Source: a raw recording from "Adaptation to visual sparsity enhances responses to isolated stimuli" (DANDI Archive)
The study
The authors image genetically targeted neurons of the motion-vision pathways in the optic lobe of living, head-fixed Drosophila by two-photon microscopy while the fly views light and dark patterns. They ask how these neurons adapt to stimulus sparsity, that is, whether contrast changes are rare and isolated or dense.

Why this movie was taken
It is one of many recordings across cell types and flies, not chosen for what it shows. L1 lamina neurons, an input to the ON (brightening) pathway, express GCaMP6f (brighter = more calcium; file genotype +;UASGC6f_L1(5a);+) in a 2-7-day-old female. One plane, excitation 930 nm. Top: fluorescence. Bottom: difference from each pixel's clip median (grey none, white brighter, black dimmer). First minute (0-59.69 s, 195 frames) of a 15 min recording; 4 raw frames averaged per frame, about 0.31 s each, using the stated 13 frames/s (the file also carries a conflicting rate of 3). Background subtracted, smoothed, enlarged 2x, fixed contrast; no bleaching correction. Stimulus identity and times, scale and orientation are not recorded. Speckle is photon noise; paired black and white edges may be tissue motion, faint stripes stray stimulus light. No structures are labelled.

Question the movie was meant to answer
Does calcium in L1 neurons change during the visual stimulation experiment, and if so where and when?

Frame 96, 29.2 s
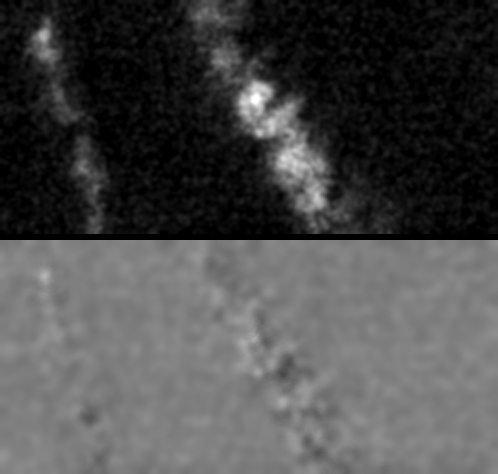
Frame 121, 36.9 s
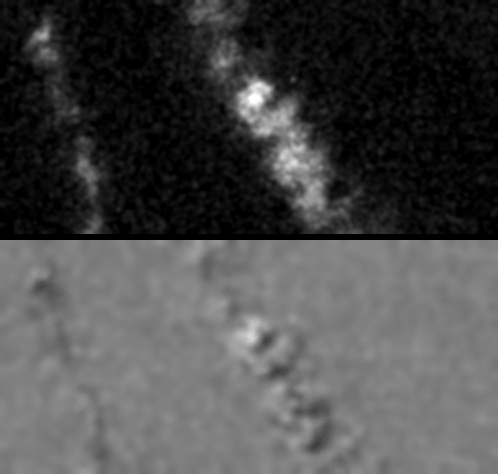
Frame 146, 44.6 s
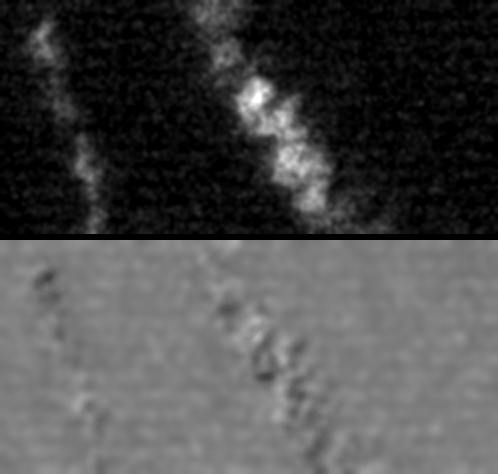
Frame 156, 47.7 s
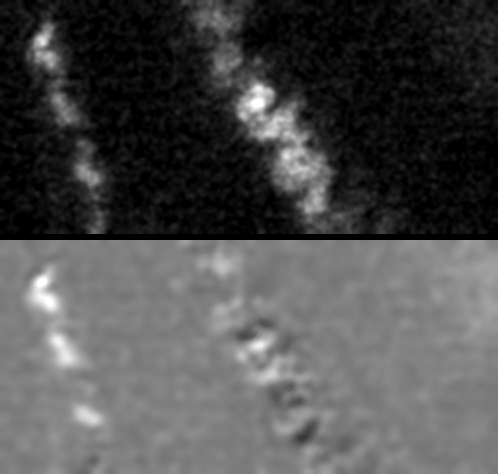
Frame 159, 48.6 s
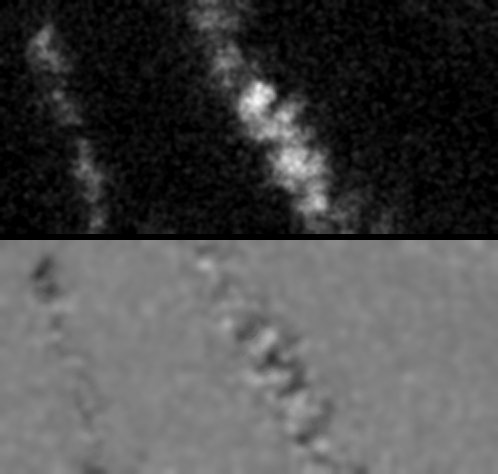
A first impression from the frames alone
The lag between the two L1 bands changes sign from wave to wave, so the bands may view different places and not be the M1 and M5 layers of the same columns. Frames and notes: the thin band leads the thick band near 27 and 56 s. The thick band leads near 39 and 48 s. At 27.1 s the thin band is about 50% up while the thick band is flat, and at 39.1 s the lowest thick-band terminals are bright while the thin band is below its median. Established: one L1 axon supplies both of its medulla terminals, so M1 and M5 of one column should rise almost together. Inference: a fixed kinetic difference cannot reverse its sign, so the lag is probably spatial. Either an oblique optical section samples different columns in the two layers, or one band is not the layer the notes assumed. This also affects any direct comparison of the layers.

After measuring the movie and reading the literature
Two L1 bands see shifted places, as expected
In one fly, the order in which two bands of the same fly visual neuron light up reversed across four brief visual events, which is what a moving pattern should do when a small picture frame shows different, slanted columns of the eye's map in each band.

Each L1 neuron carries one point of the image down a column and ends in two medulla layers. The first reader noticed that two L1 bands swap order between brief waves. In this one movie that is correct in 4 of 4 waves: thick minus thin is +0.42, -0.51, -0.37 and +0.31 s. The values barely change with fit width or registration, and six flicker peaks, when the bands rise together, differ by at most 0.12 s. Four-frame averaging blurs both bands alike and does not create a sign change.

What is untested comes first: no file says what moved or where, no receptive field was mapped, and no single axon was followed. The cause is therefore inferred. If waves 1/2 and 3/4 are opposing directions, adding their arrival times removes position, and the sums then agree between bands within 0.3 frame, leaving a fixed delay near 0.1 frame. The order along the thick band reverses as well; in the thin band it does so in waves 2-4, while wave 1 is flat. This is how a moving pattern should cross a retinotopic map.

The reader's next step, that the bands may not be M1 and M5 of the same columns, is half right. Faint neurites between the bands slope from upper right to lower left, so most thick terminals in view face thin terminals below the frame. Of ten segment pairs at the same image level, nine show the full reversing lag; of four pairs along the oblique direction, none does. A plane fit gives equal-latency directions of 114° and 146°, bracketing the neurites' 135-140° by eye. Slanted columns and a small crop suffice; a mistaken layer is not needed, though not excluded.

Some results go against this. All four oblique pairs, which share segments, keep a lag of about +1 frame in wave 1. The angle window was chosen after seeing the data, and an automated neurite angle was noisy.

Both other L1 movies share the wave windows, and their left band reverses order between waves 3 and 4, but other2 does not between waves 1 and 2, and neither can test the lag between bands. The corner carries its own fixed delay.

The record does not mention this; the paper was not found. Retinotopic lamina input is already stated in print, and L1 terminals have been imaged with moving edges. What remains is a caution: compare the layers along the column axis. Receptive-field mapping in the full 15 minutes would settle the wave 1 residual.

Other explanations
1. One band is not an L1 medulla layer: about 4%. For: nothing is labelled. Against: zero lag and same polarity in flicker, compatible two-dimensional map, neurites running between the bands. Not excluded.
2. Fixed kinetic difference as the main cause: about 1%. Against: sign reversal, matching pair sums.
3. Motion, noise, stray light, frame averaging or the clip choice: about 3%. Four raw frames are averaged, giving 0.31 s bins; lags are 1.0-1.65 bins and flicker nulls at most 0.4 bin, and averaging acts on both bands alike. Within-frame scan time is far shorter than a bin (inference). Stray light would be shared. Weak point: thick responses are 7-12%.
4. True receptive-field mismatch between terminals of the same axons: about 4%. For: wave 1 residual in 4 of 4 facing pairs. Against: waves 2-4 average near zero in the same pairs.

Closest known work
PMC13211874 (opened in passages) is nearest for the explanation: it states that lamina cells carry signals retinotopically to the medulla; its imaging is of C2/C3, Mi1, T4/T5, not L1. PMC8967382 (opened in passages): L1 terminal GCaMP6f in layer M1 with moving ON edges; same cell and indicator; no lag between layers in the passages read. PMC7485980 (opened in passages): L1/L2 imaging with serotonin; no such lag. PMC5991427 (not opened): columns and layers of the visual system. What is left as new: only a practical caution that bands at the same image height need not be the same columns, which follows from known anatomy.

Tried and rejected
Corner as a pure position marker: rejected for its fixed delay of about 1.3 frames; in other2 it also has extra peaks when the band's flicker response falls. Thick/thin lag in other2 and other3: discarded as too weak. The other2 corner wave-4 fit failed at 180.0; its trace peaks at 189. Automated neurite angles: noisy, one region 24° at coherence 0.15. Checks and part of 20 failed with script errors and were rerun.

